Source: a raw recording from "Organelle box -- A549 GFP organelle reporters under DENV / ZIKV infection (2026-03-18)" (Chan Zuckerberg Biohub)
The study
Live A549 human lung adenocarcinoma cells, each well carrying one GFP-tagged organelle marker, were imaged every 6 h in two uninfected wells, one dengue-infected well and one Zika-infected well per marker. The collection lets organelles be compared with and without infection.

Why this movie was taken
It is one field of an uninfected control well (A6), one of 18 control fields with this marker; it was not chosen for what it shows and may be uneventful. Left panel: GFP-tagged RAB11A, a marker for recycling endosomes, as a maximum projection that may not span the cells' whole depth, shown with gamma 0.7 and fixed contrast; the brightest parts can saturate. Right panel: label-free phase of the same field, one plane, reconstructed from brightfield. Spinning-disk confocal, 0.353 µm per pixel. Only 4 frames, at 0, 6, 12 and 18 h after the first; filming began a few hours after virus was added to the infected wells. Cells can move, divide or detach unseen between frames. Bleaching, drift and focus are uncorrected. Machine-predicted nucleus and membrane channels are not shown.

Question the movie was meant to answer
Without virus, how do the RAB11A signal and the cells' number, shape and arrangement look over 18 h, and what changes, if anything?

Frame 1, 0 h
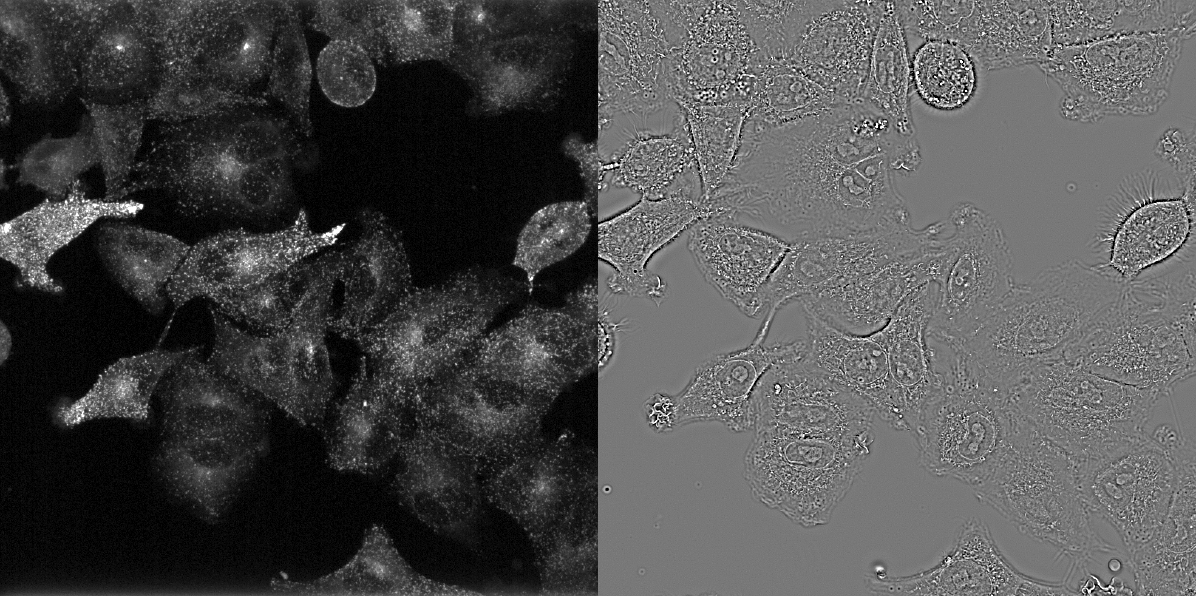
RAB11A is a small GTPase that, in its GTP-bound form, sits on recycling endosomes and recruits motors and tethers. In many cells these vesicles gather around the centrosome, where they associate with appendages of the mother centriole [PMC8933627], then carry internalised receptors and adhesion proteins back to the plasma membrane along microtubules and actin. These A549 cells are uninfected, so the field sets the baseline for how that system and the cell sheet behave over 18 h, against which dengue and Zika effects can be judged.

At the start, the cells form a subconfluent, loosely joined epithelial patch, with about a quarter of the substrate still bare. Most are flat, with nuclei and nucleoli clear in phase; one large flat cell appears to hold two nuclei pressed together beside a single RAB11A cloud. RAB11A marks fine puncta throughout the cytoplasm, and many cells also gather it beside the nucleus, as expected of a pericentrosomal recycling compartment. A few cells at the patch edge are much brighter and pack puncta into pointed tips, which could reflect higher expression, thicker cell bodies, membrane delivery to a protrusion, or a tail being pulled in. Folded, ruffle-like lobes at gap-facing edges carry far less signal than the tip beside them. A thin, puncta-bearing strand joins two cells, perhaps a retraction tail or a leftover division bridge. One cell is round, with a RAB11A-bearing rim and no visible nucleus, possibly mitotic or loosely attached, and a spindle-shaped one is fringed with fine fibres, suggesting it has pulled in from a wider footprint.

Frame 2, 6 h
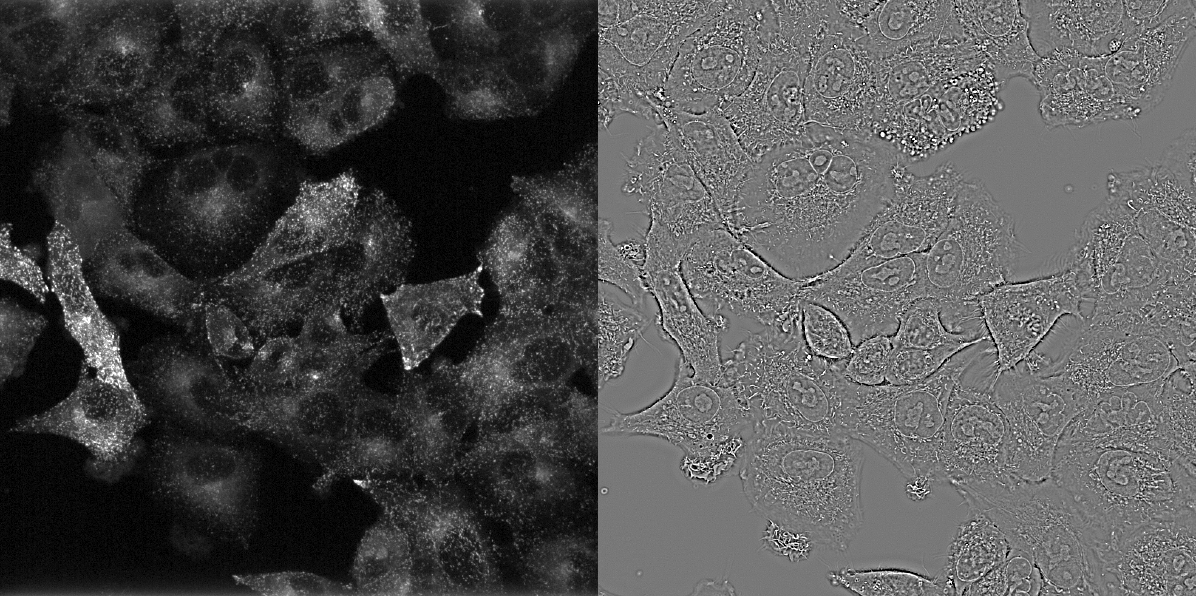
The uninfected sheet is filling in rather than deteriorating: cover rises from about 75 to 85% of the field and a hand count gives more nuclei, roughly 33 to 46, so new cells have entered or been born here, not only stretched. RAB11A mostly keeps its layout of scattered puncta plus juxtanuclear clusters. One cell is an exception, with smooth, nearly puncta-free signal that also overlies its nucleus; its tagged RAB11A may be largely cytosolic, or the GFP may have been cleaved off. The brightest cells remain bright relative to their neighbours, one now elongated and touching another, which favours higher expression over a brief delivery burst. The large puncta-packed tips seen earlier are gone, but a triangular cell now shows small intense spots at corners that trail fibres, so RAB11A-rich corners may also mark retracting edges. The thin strand has disappeared.

A cluster of small, compact, sharp-edged cells has appeared mid-patch; these are probably recent daughters, though no division was caught. The large flat cell is clearly binucleate, with a single RAB11A cloud consistent with a shared centrosomal region, and a third, smaller round body with a nucleolus-like core sits against its nuclei and excludes RAB11A, as a small extra nucleus would. Where the round cell stood, a thick, granular, partly spread body now holds what look like two nuclei; this fits a mitotic cell that has divided, although reattachment is also possible. The fibre-fringed spindle cell is no longer identifiable; it may have spread or migrated, and could even be the fibre-trailing triangle.

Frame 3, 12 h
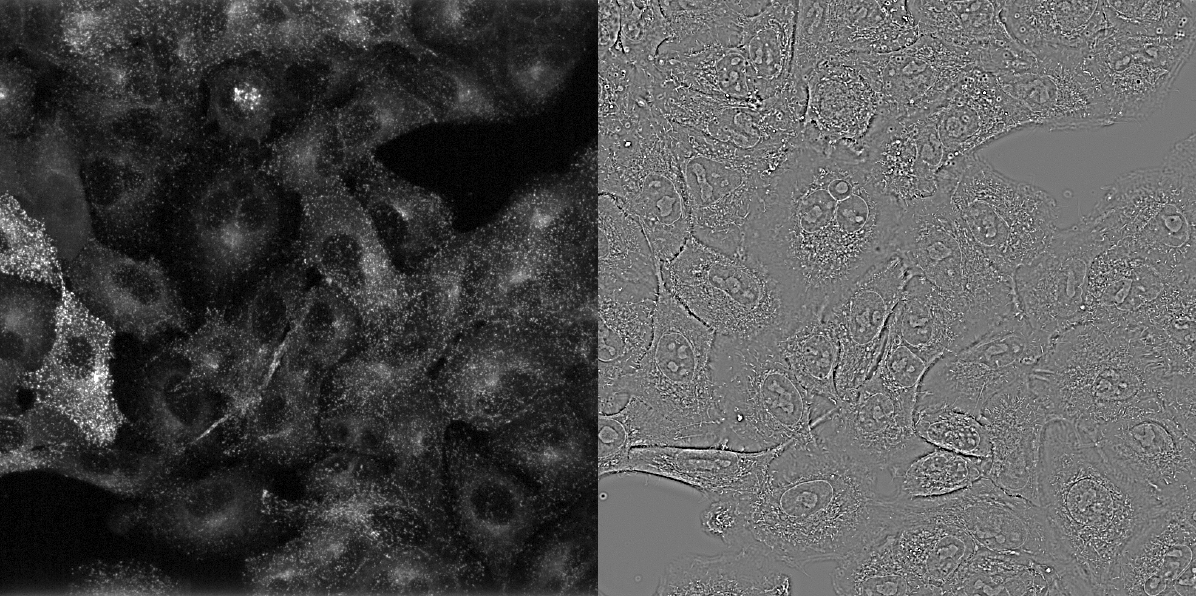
The uninfected sheet is moving toward confluence: cover reaches about 94% of the field and nuclei number roughly 54, while covered area per nucleus keeps falling, so added cells, from division or migration, do more to close the gaps than stretching does. The elongated RAB11A-bright cell appears to have broadened into a polygon, keeping dense puncta and a juxtanuclear focus, and a thin strand joins it to its bright neighbour. Its persistent brightness further supports higher expression. The smooth, puncta-poor cell beside them is unchanged, so its diffuse RAB11A is a stable trait of that cell over hours rather than a passing state. The bright triangular cell can no longer be identified.

The mid-patch compact cells have probably flattened and spread, while two others now lie side by side, perhaps new daughters. A thin RAB11A-bearing process follows ridges in phase, suggesting a cell edge or protrusion squeezed between or over neighbours.

The binucleate cell remains undivided, its single RAB11A cloud slightly tighter. Near the patch top, one compact, granular cell about 25 µm across shows no clear nuclear outline and gathers large, bright puncta into a tight central cluster. Loss of the nuclear outline would fit mitosis, when recycling endosomes of human cells associate with the spindle-pole proteins pericentrin and γ-tubulin [PMC8933627], but granules could hide the nucleus, and stressed, enlarged endosomes remain possible.

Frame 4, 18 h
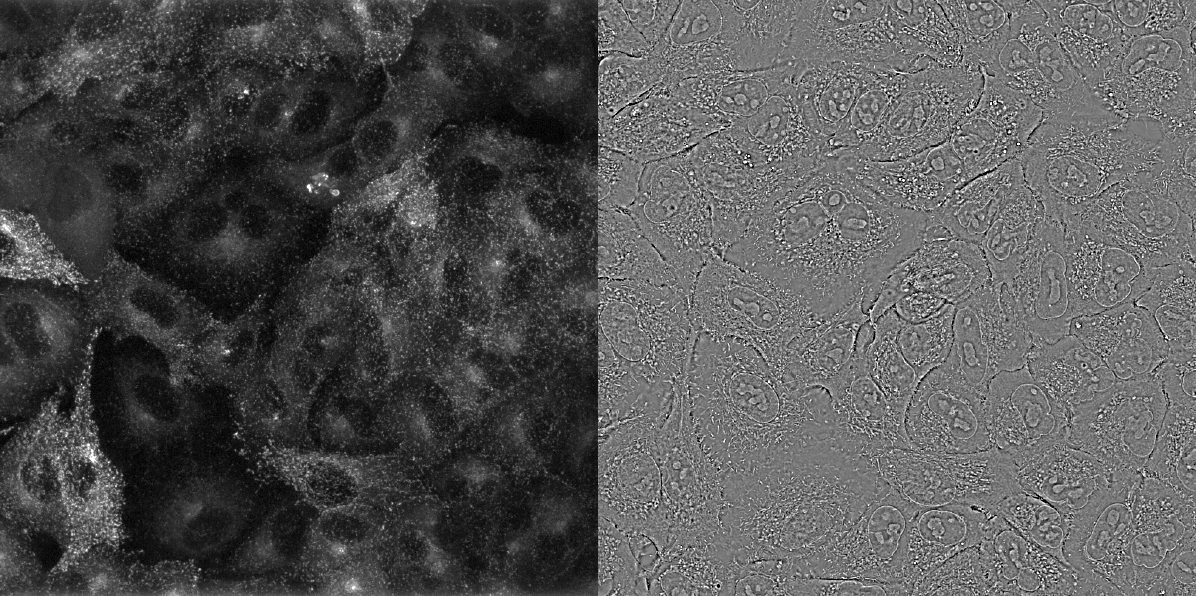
The uninfected sheet has become nearly confluent: cells fill both large gaps, leaving at most a chink about 10 µm wide. Nuclei now number roughly 63, and covered area per nucleus has fallen by about 30% since the start, so added cells, by division or migration, closed the sheet more than spreading did. Phase shows nuclei and cytoplasm even in the large areas where RAB11A looks dark, so those hold flat, low-signal cells rather than bare substrate. Mid-sheet, compact, dark-edged cells lie partly over one another, a sign of local crowding.

The two bright neighbours have lost their connecting strand. The lower one has shifted into the former gap, trailing a puncta-lined taper toward the old contact, probably a retraction tail. Two nuclei now lie in its bright area with a boundary between them in phase, and RAB11A is roughly twofold or more brighter on one side, so these are probably two cells; overlap with a dimmer neighbour fits the inequality better, but division is not excluded.

The tight RAB11A cluster near the patch top has shrunk to a small bright spot, and adjacent nuclei occupy that region, which fits division but does not prove it. Ring-like bright structures, up to about 2.5 µm across, have appeared some 40 µm away in what looks like a different, granular cell, which held only ordinary puncta at 12 h; they may be swollen endosomes.

The compact pair has probably flattened. The binucleate cell remains undivided, its single RAB11A cloud looser again. Across 18 h, scattered puncta and juxtanuclear clouds persist in most cells while they rearrange, and the one smooth, puncta-poor cell stays smooth, giving a stable baseline despite strong cell-to-cell variation.

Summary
RAB11A marks recycling endosomes, which in many cells gather near the centrosome and return internalised receptors and adhesion proteins to the plasma membrane. In most of these uninfected A549 cells, that layout of scattered puncta plus juxtanuclear clouds persisted while the sheet filled in.

At 0 h, cells formed a loose patch covering about three quarters of the field, and a few bright cells packed puncta into pointed tips. By 6 h (about 85% cover), those large tips had gone, though small intense spots appeared at the corners of another cell, and small compact cells, probably recent daughters, had appeared mid-patch. By 12 h (about 94%), one compact cell near the patch top, with no clear nuclear outline, held a tight cluster of large bright puncta. By 18 h, cells covered all but a small chink, and most of that cluster was gone. A hand count gives about 33, 46, 54 and 63 nuclei, and covered area per nucleus fell from about 1,000 to 700 µm². Added cells, from division or migration, therefore closed the gaps more than spreading did, though no division was caught.

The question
The movie answers partly. Without virus, the sheet went from patchy (0 h) to nearly confluent (18 h), and nuclei nearly doubled, though migration into the field could contribute. Three other control fields, from both uninfected wells, also filled to 99–100% cover by 18 h. Protruding edge cells gave way to closely apposed polygons and elongated cells. RAB11A puncta and juxtanuclear clouds appear in all four frames, with strong cell-to-cell brightness differences and no sheet-wide collapse or dispersal. One cell instead keeps smooth, puncta-poor signal from at least 6 to 18 h, so a diffuse pattern in a single cell is not by itself evidence of infection. Widespread detachment or death is not evident, although individual losses could be missed. Six-hour gaps prevent reliable lineage tracking, and one field cannot establish typical rates. Infected comparisons should account for density, which changes substantially even here.

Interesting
1. A cell with two nuclei and one RAB11A cloud beside them remains undivided from 0 to 18 h; a smaller round body that excludes RAB11A lies against its nuclei at 6, 12 and 18 h. Failed cytokinesis with clustered centrosomes and a large micronucleus is possible; RAB11 matters for cytokinesis, since a FIP3 mutant that cannot bind it makes HeLa cells binucleate [PMC3310825], but nothing here shows that RAB11A caused this. Binucleation is fairly certain, the rest speculative. Test with DNA, lamin and centrosome labels and minute-scale imaging.

2. Large bright puncta cluster in one cell at 12 h, and ring-like structures up to about 2.5 µm across appear at 18 h about 40 µm away, in what looks like a different cell. The first fits mitotic clustering; either could be swollen endosomes or engulfed debris, and they are probably separate events. Test with faster 3D imaging, a mitotic marker and LAMP1 or EEA1.

3. RAB11A-rich tips and corners appear on cells beside gaps at 0 and 6 h and are not evident once gaps close. RAB11A and RAB11B have been linked to filopodium-tipped protrusions in invading cancer cells [PMC12227070], so free edges may favour peripheral recycling, but some bright corners trail fibres and may be retracting, and expression and thickness confound this; confidence is low. Test by scratching a confluent sheet, using a membrane or volume marker, and tracking transferrin or integrin recycling.

